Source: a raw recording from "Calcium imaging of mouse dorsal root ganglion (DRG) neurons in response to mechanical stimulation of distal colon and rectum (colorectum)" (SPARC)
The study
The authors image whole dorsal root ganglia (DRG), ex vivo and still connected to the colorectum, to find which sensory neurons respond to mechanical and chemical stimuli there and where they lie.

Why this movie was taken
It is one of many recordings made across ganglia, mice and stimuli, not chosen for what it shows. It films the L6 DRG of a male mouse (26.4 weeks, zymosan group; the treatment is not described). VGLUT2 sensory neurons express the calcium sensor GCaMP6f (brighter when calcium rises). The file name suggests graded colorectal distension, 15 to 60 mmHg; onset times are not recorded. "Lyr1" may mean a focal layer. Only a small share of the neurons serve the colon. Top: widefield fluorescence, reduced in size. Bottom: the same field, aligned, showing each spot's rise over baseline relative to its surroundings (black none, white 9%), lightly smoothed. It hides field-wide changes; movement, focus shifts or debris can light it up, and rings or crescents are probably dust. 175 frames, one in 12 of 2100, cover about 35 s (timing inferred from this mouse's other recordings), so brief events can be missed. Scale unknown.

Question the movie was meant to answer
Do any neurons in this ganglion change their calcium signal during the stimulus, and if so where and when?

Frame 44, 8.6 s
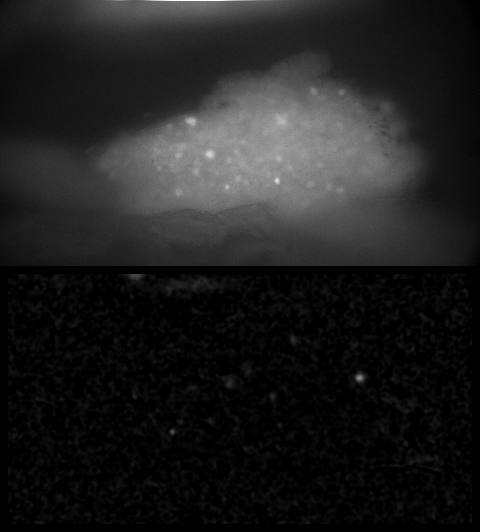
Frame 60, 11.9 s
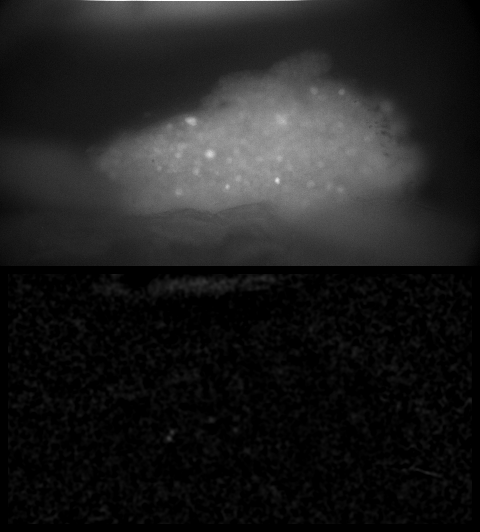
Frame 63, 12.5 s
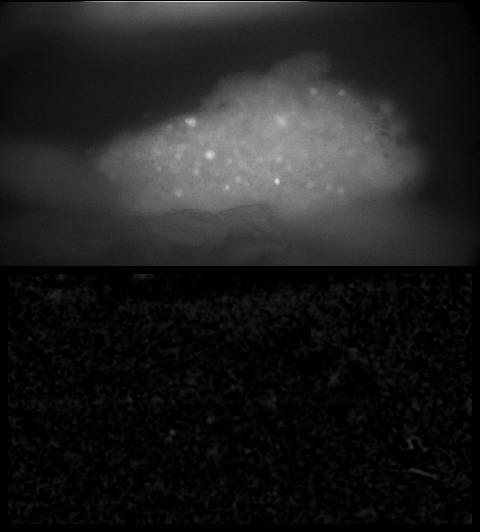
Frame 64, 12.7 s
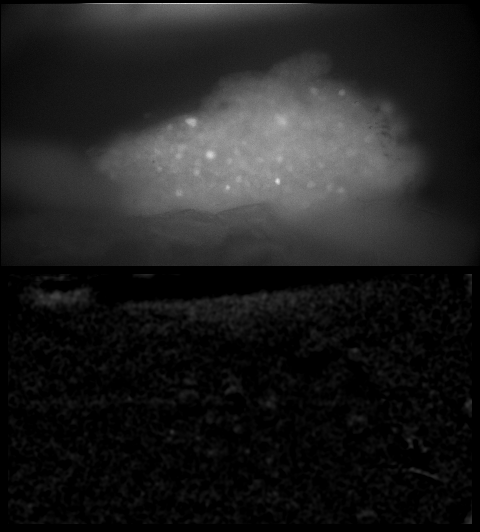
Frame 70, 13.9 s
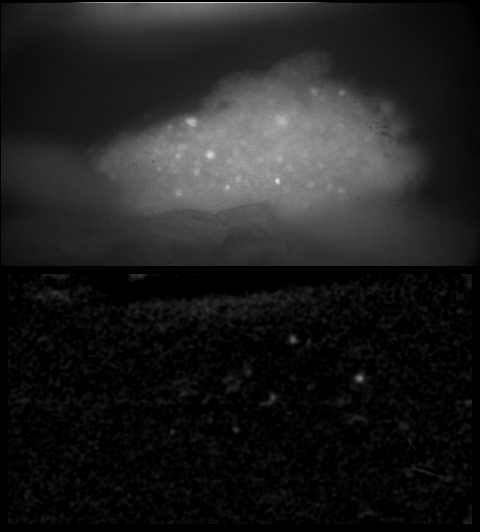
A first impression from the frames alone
Three neurons switch on and off together in four phases of about 5 s, like afferents following a pressure staircase. Seen: the blunt-end soma and, more variably, the pair are active from about 6.5, 13, 19 and 25.6 s, each time for about 5 s, with nearly silent gaps (12.5, 18.3 and 24.9 s). There is no fifth phase. The somata that look brightest at rest do not follow. Established: 5 s steps at four pressures have been used in this type of preparation. Inference: these are the best candidates for colorectal distension afferents. The blunt-end cell would have a low threshold, because it already responds in the first phase.

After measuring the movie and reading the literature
Three ganglion neurons follow four bowel-stretch steps
Three sensory nerve cells in a mouse ganglion switch on and off together four times, about 5 seconds each, most likely because the attached bowel is being inflated in four pressure steps.

The test that would settle this, a pressure log or an unstimulated recording, does not exist here. What follows rests on movement timing and comparison between stimuli.

Three cell bodies in this L6 ganglion behave as the first reader described. The soma near the blunt end rises 5.5, 9.3, 11.9 and 11.1% in four phases and falls to 0.15-1.6% between them. The left cell of the pair rises 3.0-6.3%, the right 1.7-7.7%. Three of three pass a shift test, the right one barely (p 0.048), and it is near noise in phases 1 and 2. A weak fourth cell may join them.

Movement is the obvious danger: tissue shifts at these moments, sharpness drops by up to 6.6%, and dust follows the phases at about 1%. Yet none of 111 other bright spots rises by more than 0.9%, and the changes are round and soma-sized. Most tellingly, in one distension movie (Lyr0_2d) sharpness rises with the phases rather than falling, and the blunt cell still brightens.

The data processing could not readily have made the pattern. I used the raw panel, not the rise-over-baseline panel. The ratio to surroundings removes field-wide flicker, so sampling one frame in 12 cannot turn lamp flicker into a 6-s cycle in single cells. Brief events between kept frames remain invisible.

The movement also helps. Padding left by the depositors' alignment marks when the tissue was pulled: about 12.5-12.9, 19, 25.5 and 30.4 s. These are the phase boundaries, though phase 1 has only a slight drift. The same sequence recurs in both other distension movies. The blunt cell follows in 3 of 3 distension movies; counting all cells, 7 of 9 cell-movies follow, against 0 of 9 in three shear movies. The two failures are the pair in Lyr0_2d, and the two 2d movies may be one trial.

The laboratory's papers describe this stimulus, 15, 30, 45 and 60 mmHg in 5-s steps, and low-threshold afferents answering all four. That these are distension afferents is well supported. Colonic origin, pressure per phase and 'low threshold' are inferred, and I claim nothing beyond these three cells.

As biology this is ordinary: PMC6513768 classified 791 such afferents. One detail is left over. The left cell ignores phase 1 in both 2d movies and responds in 3d at half its phase-4 size, with similar focus. It is one cell with unknown trial order; I give a real change of sensitivity about 10%.

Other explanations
1. Movement or focus artefact locked to distension, p about 0.04. For: movement steps coincide with phase onsets; sharpness correlates with the cells; dust crescents follow the phases at about 1%. Against: the sharpness change reverses sign in Lyr0_2d while the blunt cell still brightens; phase 1 has under 0.5% sharpness change and sub-pixel drift, yet the blunt cell rises 5.5%; none of 111 control spots rises above 0.9%; the blobs are round.

2. Spontaneous rhythm of about 6 s, p about 0.01. For: no unstimulated recording. Against: quiet before 6 s and after 32 s; phases match tissue movement; autocorrelation at 6.4 s is 0.54, 0.37, 0.48 for the blunt cell in the distension movies and 0.04, -0.02, -0.03 in the shear movies.

3. Afferents of another organ, or somata and nerve pulled directly by the distension, p about 0.05. No retrograde label or nerve block; not tested. Against: only a few cells respond, and amplitude does not track displacement.

4. Not four ascending pressures (repeats or another order): about 0.1 within the main explanation. Later recruitment in the 2d movies favours ascending steps.

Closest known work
PMC6513768 (opened) is nearest: same preparation, mouse line, ganglion and stimulus; 791 afferents; 5-s steps; in L6 34% LT-muscular, 18.4% muscular-mucosal, 18.2% HT-muscular. Same: step-driven GCaMP6f responses to distension in L6. Differs: different mice, no zymosan group in the parts read, and no test there of one cell's threshold across repeated staircases. Only that last point is left as possibly new.

PMC7991386 (opened): same classification and protocol, two focal planes, 456 neurons; warns that GCaMP6f cannot quantify sensitization.

PMC3791392 (not opened, abstract opening only): stretch-activated firing at mouse colorectal nerve endings; different recording site.

PMC3330779 (could not be opened): title concerns long-term sensitization of colorectal afferents.

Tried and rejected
Phase correlation with a newer library argument failed; replaced by windowed cross-correlation. Random-pixel controls in a check had tails of -15 to +5.6% from edges and overlap with active cells, so I used the 111 bright spots. The wide peak search in a check can bias positions; repeated with 2-3 px tolerance. Dust tracking was noisy and saturated near 1.5 px, so padding served as clock. The automatic active-spot list (15 spots in the main movie) missed the pair and included dust crescents, so I do not use it as a count of neurons. Whether the 2d movies are one trial could not be settled: high-passed blunt traces correlate 0.59 at 0.8 s lag, which shared stimulus timing alone could give. In Lyr1_1s the blunt cell has per-phase z of 4.1-7.0 in the same windows, which looked like a counterexample; the shift test gives p 0.081 with best lag elsewhere and autocorrelation 0.04.

